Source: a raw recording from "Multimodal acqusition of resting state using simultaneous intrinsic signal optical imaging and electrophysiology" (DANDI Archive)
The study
Sensorimotor cortex of two anesthetized squirrel monkeys was recorded at rest, over 35 sessions, with intrinsic signal optical imaging and a 32-channel linear electrode array at the same time. The collection allows spontaneous blood-related fluctuations to be compared with local neural activity.

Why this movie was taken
It is one session of that collection: adult male monkey W (6 years), array in a somatosensory site, no stimulus. No dye is used; 630 nm light reflected from the cortical surface is imaged. Left: still reference photo of the surface vessels, repeated in every frame. Right: reflectance change (dR/R); mid-gray is none, darker usually means more deoxygenated hemoglobin, brighter less. This is a slow, indirect sign of neural activity; single cells are not resolved. Harsh black-and-white speckle is likely glare, the electrode or noise. The clip has 160 frames, 0 to 159 s, 1 s apart, each the average of 2 raw frames (977-1296 of 1810, so an excerpt). The authors' processed signal, apparently filtered to slow fluctuations, is shown with 0.7 px smoothing and fixed contrast of ±0.044%. No motion correction was added. Scale is not recorded; orientation may be rotated or mirrored. The electrode signals are not shown.

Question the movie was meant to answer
Does reflectance change across the cortical surface and its vessels at rest, and if so, where, when and in what pattern?

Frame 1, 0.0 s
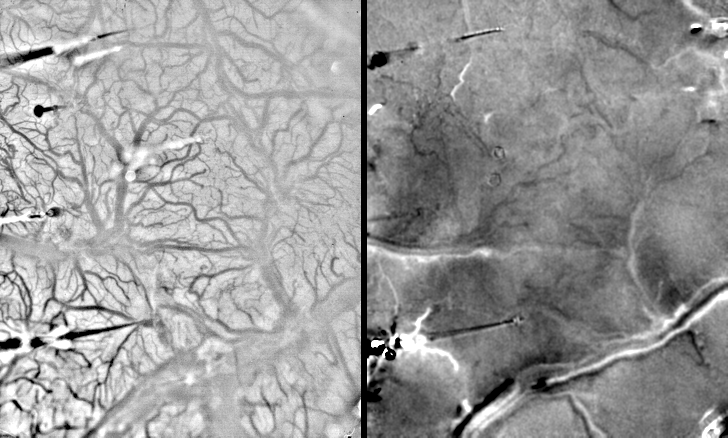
The system is the resting somatosensory cortex of an anesthetized squirrel monkey, with neurons, glia and capillaries lying beneath a branching network of pial arteries and veins. Spontaneous neural activity consumes oxygen, and neurons and astrocytes signal nearby arterioles to dilate. Fresh blood then usually arrives in excess and washes deoxygenated hemoglobin into the draining veins. At 630 nm that hemoglobin dominates absorption, so reflectance follows the balance of oxygen use, blood flow and blood volume over seconds. With no stimulus, the movie asks whether this balance drifts on its own, and whether tissue patches and vessels drift together.

The cortex is already away from a uniform baseline. Tissue beside the horizontal trunk vessel and around the array-like shaft is mottled with darker patches, consistent with more deoxygenated blood, while neighboring territories sit near or slightly above baseline. Large vessels differ most: the horizontal trunk and the broad vessel across the lower cortex carry bright bands, probably less deoxygenated or less blood, though their paired dark edges could also come from caliber change or slight brain movement. Many fine branches farther up are faintly dark. One frame cannot show whether these states are rising or falling, nor securely separate arteries from veins.

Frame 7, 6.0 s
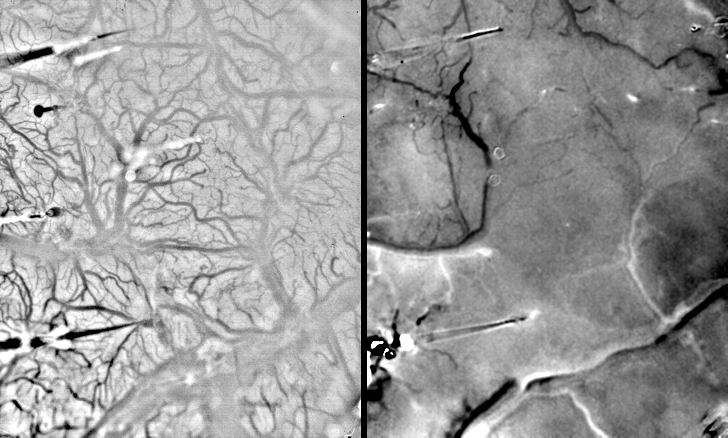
Resting cortex redistributes its oxygen balance region by region. Over six seconds the darker tissue around the array and below the horizontal trunk rises well above the field average, as does the left-hand territory above it, consistent with inflow outpacing oxygen use. Meanwhile the tissue patch inside the curved vessel on the opposite side darkens. A drift shared by the whole cortex could not be seen here, because the processed signal holds the field average almost constant; that step also forces some patches to look opposed, a known bias in resting-state work (PMC4923135).

A branching vessel bordering the upper brightening territory darkens progressively from about 1 s, and another near the top follows by 5–6 s. Darkening after its territory was dark suggests a vein carrying away earlier deoxygenated blood, though arterial dilation could also darken it. Its dark line continues along the near side of the horizontal trunk while the far side stays bright, with bright branches joining from below. Side-by-side streams of unmixed venous blood probably explain the trunk's bands better than the caliber change or movement I suggested earlier, and the angles of the joining branches suggest leftward flow.

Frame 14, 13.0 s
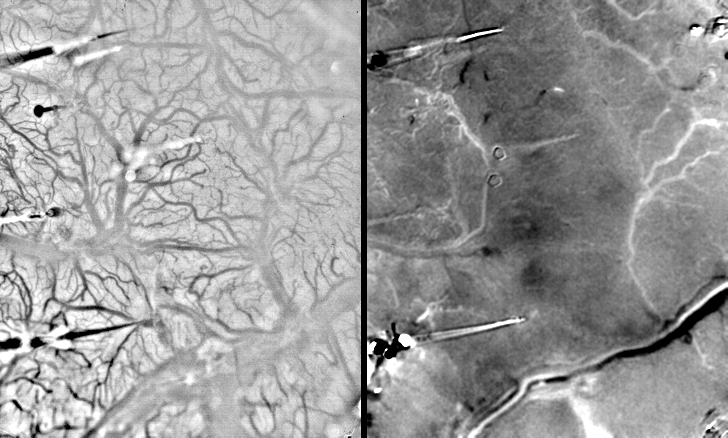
The cortex reverses its regional pattern: patches that were well supplied lose their surplus, while the patch inside the curved vessel recovers. From about 8 s its dark center fades, reaching baseline or above by 13 s, so fresh inflow probably now exceeds oxygen use there. Central tissue instead darkens and develops focal spots, and tissue around the array falls back, suggesting less inflow or more oxygen extraction.

The dark upper branching vessel turns bright along much of its course by 10–13 s, after its territory had brightened, which supports a draining vein carrying a delayed record of local blood oxygenation. A short upper segment stays dark, perhaps draining different tissue.

The curved vessel's trunk brightened before its upper branches and fades as they brighten, so simple downstream washout cannot explain it; changing tributary contributions or arterial constriction are possible. The large lower vessel's dark band extends along one edge, plausibly carrying the patch's earlier deoxygenated blood, although glare shifts leave movement possible.

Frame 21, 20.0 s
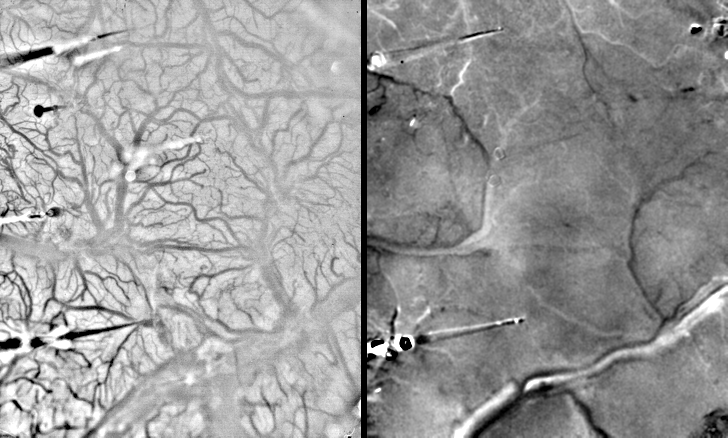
The cortex swings back the other way: central tissue climbs out of its deficit while several surface vessels become darker. The central dark foci fade from about 15 s to baseline by 20 s, and tissue near the horizontal trunk rises above baseline by 18–20 s, probably because inflow again exceeds oxygen use. A small dark focus with fine radiating lines persists, perhaps a vessel entering or leaving the cortex.

The left-hand branching vessel darkens from its upper reaches by 18–20 s while its lower stretch stays bright. Its territory was dull at 13 s and has since brightened, so this again fits a vein passing a delayed record downstream.

The curved vessel behaves differently. Its lower trunk darkens by 18 s while an upper branch is still bright, and the branches follow. This repeated trunk-first order, beside well-supplied tissue, favors an artery dilating and holding more blood, though mixed venous inputs remain possible. The large lower vessel's dark band gives way to a bright one, consistent with less deoxygenated blood arriving, although movement could contribute.

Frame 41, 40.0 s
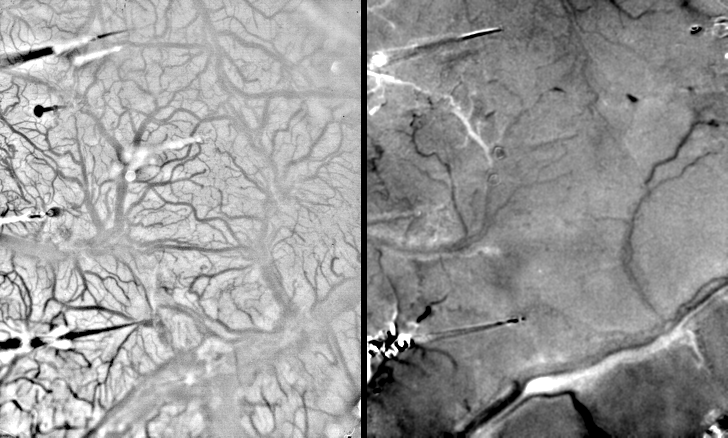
Resting cortex produces a brief, focal oxygen deficit, then recovers. Between the horizontal trunk and the array, tissue that was bright at 23 s falls below baseline by 26 s, condenses into discrete foci that are deepest at 31–32 s, and is back near baseline by 38–39 s, while the territory above the trunk brightens. A fine vessel crossing the main focus is bright and beaded at 23–28 s and dark at 35–38 s, plausibly draining that deoxygenated blood. The thin vessels on either side were already dark at 23–28 s, before the deficit, so they are not simply draining it; arteriolar dilation or blood from elsewhere could darken them. A local burst of oxygen use or a transient drop in inflow could explain the deficit itself.

Above the trunk, tributaries are bright at 27–30 s and dark by 37–40 s, although their tissue is brightest at 33–37 s, fitting delayed drainage. The trunk's upper band changes with them, supporting unmixed streams over movement.

The curved vessel brightens in its upper branches by 27 s, then partway down its trunk by 30 s, which weakens my arterial interpretation. From 35 s, however, a diffuse dark band fills the lower trunk before the branches darken at 38–40 s, so its inputs have no fixed order.

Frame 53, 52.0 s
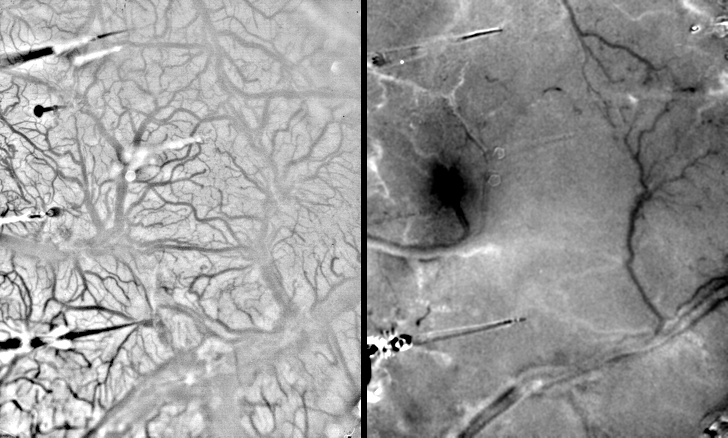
A small spot of cortex above the horizontal trunk enters the strongest focal oxygen deficit so far. The territory to its left dims broadly from 42 to 46 s and partly recovers. Beaded dark points then appear along a tributary at 48 s and merge into an intense focus with fuzzy edges, at the floor of the display from 49 s, so its true depth and peak time are hidden. The tributary's stem darkens almost together with it, and a dark stream lines the trunk's near edge by 52 s, so this vein is probably carrying the deoxygenated blood away. A burst of local firing raising oxygen use, or a local fall in inflow, could cause it; a rise in blood volume or a small bleed is also possible, and recovery would argue against bleeding.

Elsewhere, the central dark foci vanish and tissue there rises above baseline. The curved vessel narrows to one continuous dark line from its upper branch to the large lower vessel by 44 s, and its trunk deepens again as further branches darken at 48–52 s. The trunk was dark before that first branch, so the order does not reveal flow direction. Its enclosed patch stays bright until about 50 s, so the dark blood probably comes from the upper territory, unless the vessel itself is dilating.

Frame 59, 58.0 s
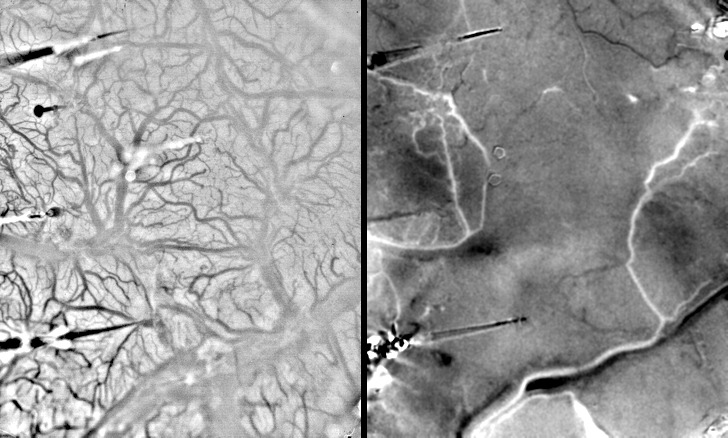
The intense focal oxygen deficit resolves, and its drainage follows. From 54 s the focus shrinks to a diffuse shadow, and the stem of its tributary turns from dark to bright by 57-58 s, which argues against the small bleed I raised and fits a brief deficit answered by fresh inflow. The neighboring branch brightens from its upper reaches down to the trunk by about 55 s, and the trunk's near edge turns bright with it. A new small dark focus appears just beyond the trunk's end at 55-56 s and deepens, so the deficit arises at another site.

The curved vessel brightens in one upper branch at 53 s, then down its trunk to the large lower vessel by 57 s, the clearest branch-first order yet and strong support for a vein. Its enclosed patch darkens meanwhile, so this better-oxygenated blood probably comes from upstream. Central tissue loses its surplus, and its fine side branches turn dark. The large vessel's bright stream begins before the curved vessel's lower end brightens, so another tributary or slight movement probably contributes.

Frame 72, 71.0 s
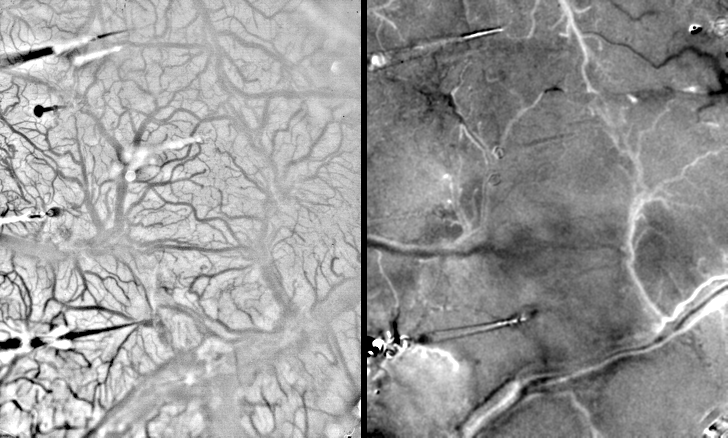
The cortex runs a chain of brief oxygen deficits around the horizontal trunk. Dark patches appear beyond its end at 60-62 s, then beside the tributary fork at 64 s. By 67 s the fork patch and another below the trunk are darkest, and both have largely faded by 71 s. The deficit crosses vessel borders, which fits tissue oxygen use or supply; a spreading event or separate foci could both explain the sequence.

The left-hand territory, dark at 58 s, turns bright by 64 s, while its branching vein darkens from the upper reaches down from 60 s, again fitting delayed drainage.

A long tributary feeding the curved vein brightens from the top from 60 s and reaches it by about 69-71 s, supporting upstream, better-oxygenated blood. A side branch darkens around 64 s, then recovers. By 71 s the enclosed patch partly recovers, a sharply bounded patch beside the array gains a surplus, and the large lower vessel loses its dark band, probably through changed venous inputs, though movement could contribute.

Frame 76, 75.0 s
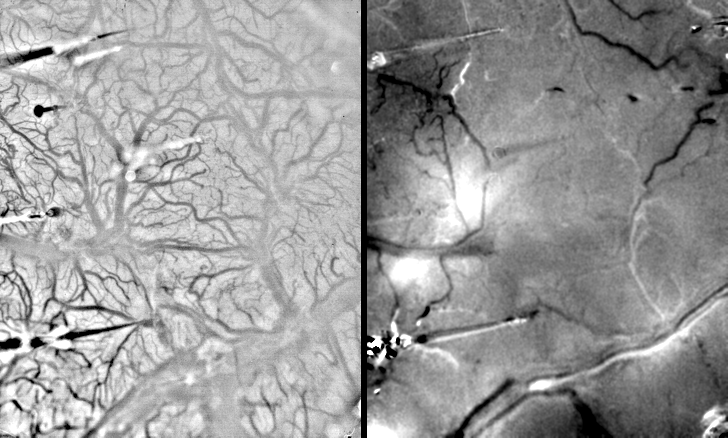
The cortex answers the recent deficits around the horizontal trunk with a strong rebound. The tissue at the tributary fork and the patch just below the trunk, both darkest at 68–69 s, reverse within about five seconds: they cross baseline at 71–72 s and reach the display's ceiling by 74–75 s, the brightest focal levels so far, probably because arterioles dilated and inflow exceeds oxygen use. Their near-simultaneous rise on both sides of the trunk suggests shared arterial supply or linked neural activity.

The fork's tributaries and the trunk turn dark meanwhile, consistent with veins still draining earlier deoxygenated blood. Two thin vessels below the trunk darken over much of their length as their tissue brightens, so dilating arterioles remain possible.

The curved vein's side tributary, bright at 71 s, darkens from its far end at 73 s to its junction by 75 s, while the trunk's brightness fades: again upstream-first. Beyond the large lower vessel, a branch flips from bright to dark and its surrounding tissue darkens with it, so that region moves opposite to the rebound.

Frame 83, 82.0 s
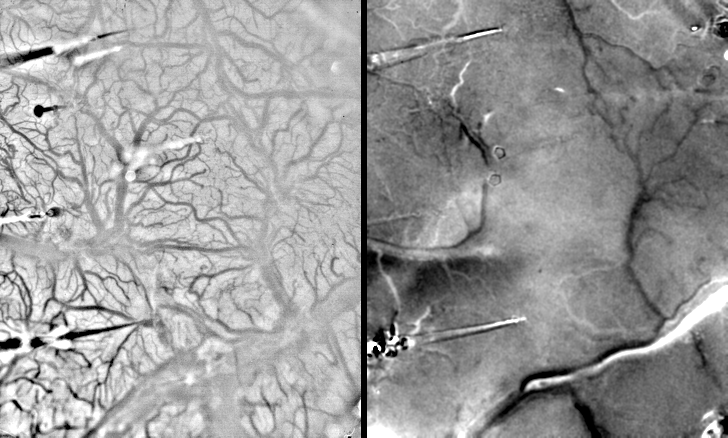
The cortex ends its rebound and overshoots into a new deficit below the horizontal trunk. The fork tissue and the patch below the trunk stay bright until about 77-78 s, then fade; the lower territory darkens from 80 s and deepens by 82 s, probably because inflow subsides or oxygen extraction rises. The fork tissue only returns toward baseline, so the two sides no longer move together.

The thin vessel nearest the array brightens at its array end by 78 s and up to the trunk by 80 s, and the trunk gains a bright stream. That order favors veins delivering the rebound's surplus over the arterioles I considered, although constricting arterioles could also look bright in darkening tissue.

The curved vein carries darkness from its side tributary's junction to the large vessel between 76 and 78 s; by 82 s the tributary clears first. The large vessel's near edge darkens past this confluence, consistent with an unmixed venous stream, though slight movement could contribute. Central tissue meanwhile rises above baseline.

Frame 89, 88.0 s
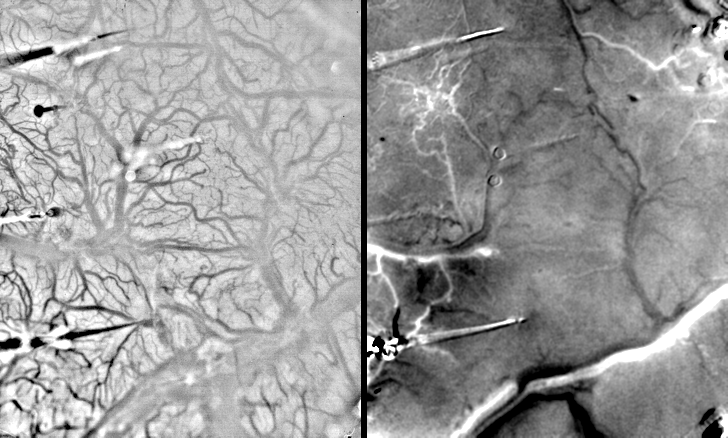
The left-hand territory above the horizontal trunk recovers from a local oxygen deficit and washes it out through its veins. At 82 s its tissue was dark, with a beaded dark stretch on the branching vein. Fine branches turn bright from 84 s, followed by a long tributary reaching toward the trunk by 85-86 s; by 88 s the beaded stretch has largely cleared. Meanwhile the stem below it darkens, so the old deoxygenated blood is probably moving downstream ahead of better-oxygenated blood.

Below the trunk, the deficit persists, then shrinks into patches by 88 s. Both thin vessels there stand out bright within dark tissue, which fits delayed venous drainage but also constricting arterioles.

The curved vein's side tributary flips from dark to faintly bright within about a second at 83 s, and the vein's lower trunk then fades. Its upper trunk stays dark although a branch beyond it brightens strongly by 86-88 s, so that branch may be an artery or drain elsewhere. Central tissue gradually loses its surplus.

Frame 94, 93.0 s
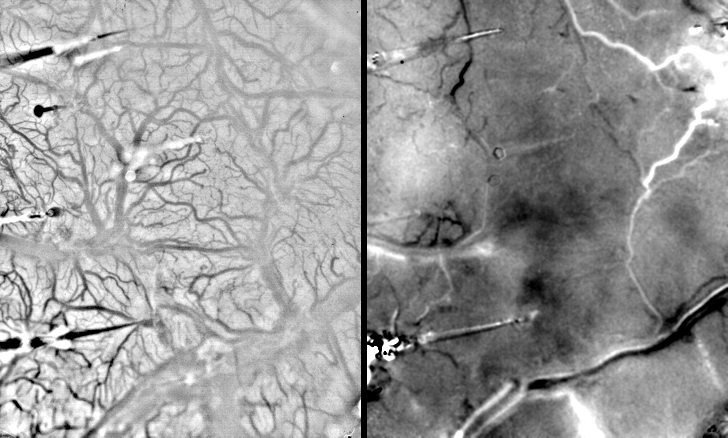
The central cortex enters a new oxygen deficit while the left-hand territory gains a surplus. Dark foci form between the horizontal trunk and the curved vein from 89-90 s and deepen through 93 s, with a fainter one inside the curve, consistent with extraction outrunning inflow at several sites.

The curved vein receives brighter blood from its side tributary: brightness reaches the junction by 90-91 s, then runs down the lower trunk to the large vessel by 92-93 s, while the upper trunk stays faintly dark. The separate branch higher up seems to brighten the trunk's top instead, supporting my suggestion that it drains elsewhere.

In the left-hand territory, fine vessels lose brightness before the tissue brightens at 92-93 s. That weakens my washout reading: they may be arterioles relaxing from constriction. A neighboring vessel darkens from 90 s, perhaps a dilating artery, though a vein is possible.

The large lower vessel's bright band narrows beside a dark edge as its far branch flips bright; changed venous streams or movement could explain this.

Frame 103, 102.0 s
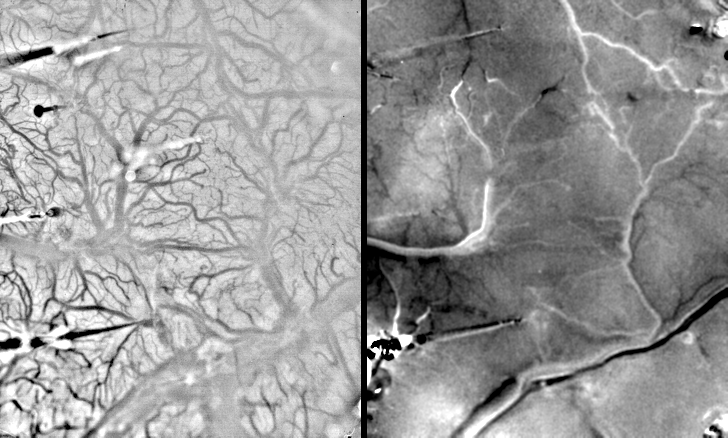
The cortex pays back its central deficit while the left-hand territory discharges a strong surplus into its veins. The left-hand tissue peaks around 96–99 s, at the display's ceiling, and fades by 102 s, probably as inflow subsides. Its branching vein's stem brightens by 98 s, the trunk's near edge with it, and the stem stays bright as the tissue fades, again fitting delayed drainage. The upper stretch becomes brightest only by 100–102 s, so tributaries probably deliver surplus blood at different times.

The central foci fade from 98–99 s and are nearly gone by 102 s, while fine side branches turn bright, consistent with better-oxygenated blood entering small veins. Between trunk and array, tissue and fine vessels darken instead, with a dark stream along that side of the trunk. The array shaft's edges also reverse contrast, but they have not changed in step with the trunk's bands, so movement is unlikely to make them.

The curved vein's upper trunk brightens along its whole length within about a second or two at 97–99 s, too fast here to show a direction. The bright upper branch joins it at its top, so my suggestion that this branch drains elsewhere now looks doubtful.

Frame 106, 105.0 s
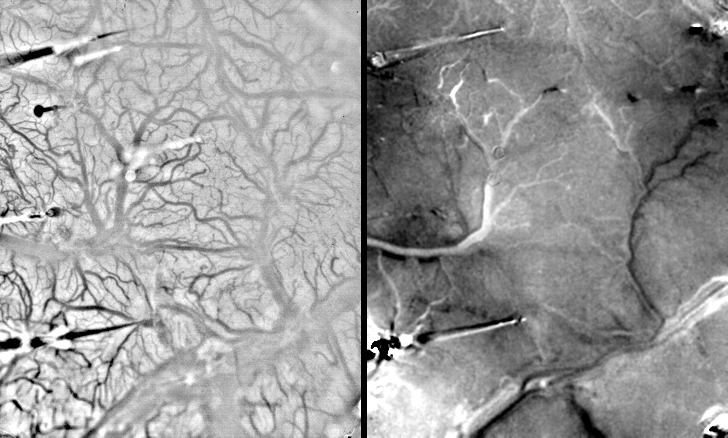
The curved vein switches from carrying well-oxygenated blood to carrying deoxygenated blood, and two inputs explain the order. Fine branches along the upper rim of the enclosed patch are already dark at 102 s. A dark stream hugs the patch side of the lower trunk and widens through 103-104 s, as unmixed venous blood would. The side tributary flips from bright to dark only by 104-105 s, together with tissue around its far end, suggesting a regional rise in extraction or fall in inflow. The upper trunk stays faintly bright, so its blood comes from another territory.

The left-hand territory tips from surplus into deficit by 104-105 s, yet its vein's stem and the horizontal trunk stay bright, again fitting delayed drainage. Central tissue rises instead, and the fork's other tributary brightens.

The large lower vessel flips from dark to bright just as the curved vein darkens, so another tributary must supply that stream or slight movement reverses its edges.

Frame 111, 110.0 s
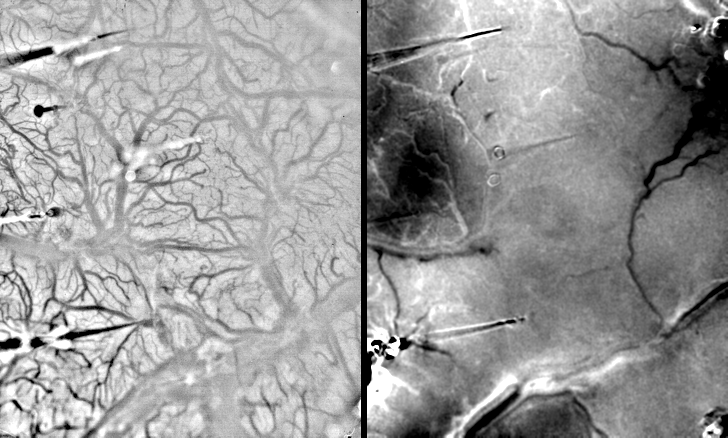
The cortex splits into sharply opposed territories. The left-hand tissue above the horizontal trunk sinks from 106 s into a broad, deep oxygen deficit, and tissue at the far end of the curved vein's tributaries darkens as strongly. Tissue between trunk and array rises instead from dark to bright by 108–109 s, as does the upper cortex, although holding the field average constant exaggerates such opposition.

Fine vessels inside the left-hand deficit turn bright by 108–110 s, while the thin vessel nearest the array turns dark, array end marginally first, as its tissue brightens. This mirrored pairing fits constricting arterioles starving one territory and dilating ones feeding the other, so my venous reading at 82 s is less secure; delayed drainage remains possible.

The branching vein's stem and trunk lose their brightness by 109–110 s, fitting exhaustion of the earlier surplus. The curved vein's tributaries and lower trunk darken further, consistent with draining the far deficit. The large lower vessel's bands reverse as the shafts' edges do, but the two have mostly changed independently until now, so movement probably adds little.

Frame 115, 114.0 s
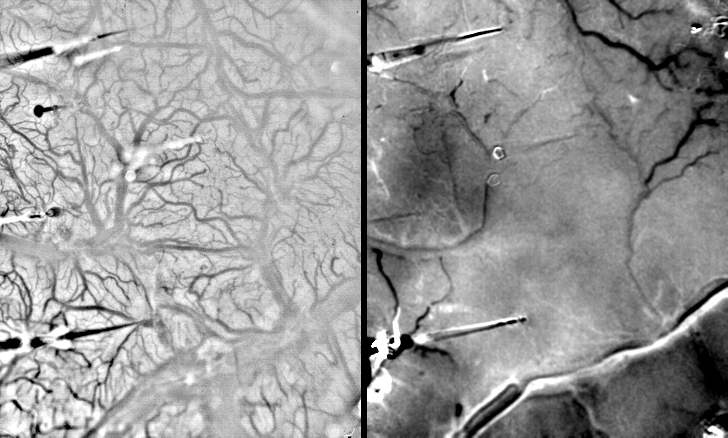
The left-hand territory recovers from its broad oxygen deficit and passes the deoxygenated blood downstream. Its dark tissue shrinks from 111 s to a shadow by 114 s. The branching vein's stem darkens from about 112 s, followed by the upper edge of the horizontal trunk, fitting delayed drainage. Bright fine vessels within the territory fade, and some upper ones turn dark; relaxing arterioles feeding the recovery or small veins clearing the deficit could both explain this.

Between trunk and array, the thin vessels keep darkening although their tissue loses brightness by 114 s. That weakens the arteriolar-dilation reading I offered at 110 s and leaves drainage of the earlier deficit plausible.

The far deficit shrinks, but its vessels remain dark and one across the upper cortex darkens further. The curved vein's lower trunk fades before its tributaries clear, so upstream washout alone is insufficient; bright twigs near its confluence may contribute. Cortex beyond the large vessel sinks into deficit as central foci fade, again out of phase.

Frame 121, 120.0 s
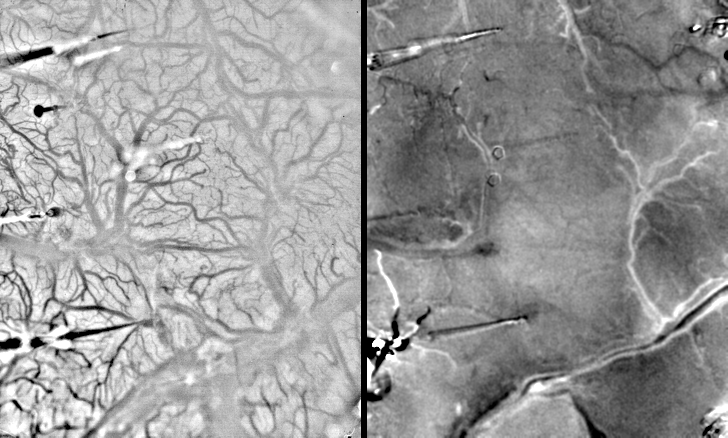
The curved vein switches from deoxygenated to well-oxygenated blood, and the first bright stream appears beside its nearest tissue. Twigs inside the enclosed patch brighten by 115–116 s, with bright blood along the patch side of the still dark trunk; the lower trunk turns bright by 117 s, and the upper trunk and side tributary follow by 118–120 s. Local twigs can therefore clear the trunk before distant tributaries do, which resolves my difficulty at 114 s. The enclosed tissue, however, darkens from 118 s as the tree peaks. Vein and patch were also opposed at 44–50 s and 58 s, so the vein may be constricting or carrying blood from elsewhere rather than passing on this patch's earlier, weak surplus.

In the left-hand territory, fine vessels and the branching vein stay dark until about 118 s. The vein's middle stretch and stem then brighten by 120 s while its upper stretch is still dark, so recovery blood probably enters through side branches. A new dark focus forms at the horizontal trunk's end from 118 s.

The thin vessel nearest the array flips to bright after its tissue's earlier surplus, which fits drainage. The large lower vessel's bands change too; the shafts reverse contrast, but mostly out of step with it, so they give little evidence of movement.

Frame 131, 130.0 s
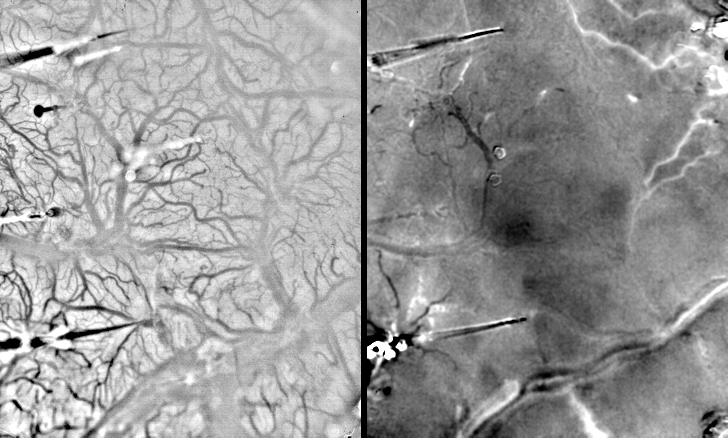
The central cortex tips from surplus into deficit, beginning at the horizontal trunk's end. The dark focus there intensifies through 123–125 s, then fine vessels radiating from it darken at 125–128 s; by 130 s they fade into a diffuse tissue focus, with further dark patches toward the curved vein and beyond the array tip. Vessels darkening before their tissue does not fit delayed drainage. Outward-spreading extraction or pooling of blood is possible, as is arteriolar dilation, though that should later brighten the tissue.

The left-hand deficit instead clears in the familiar order: as its tissue recovers, the branching vein darkens in its upper stretch by 127 s and down its stem by 128–130 s, while the trunk's bright stream fades. One side of the stem darkens earlier, where the radiating vessels join it.

The curved vein loses its bright blood along the lower trunk while its side tributary stays bright, again implying separate inputs, and the enclosed patch recovers. The thin vessel nearest the array flips to dark almost at once along its length, which gives no flow direction. The large vessel's bands change again; the shafts' shifts have not tracked them, so movement is probably a minor part.

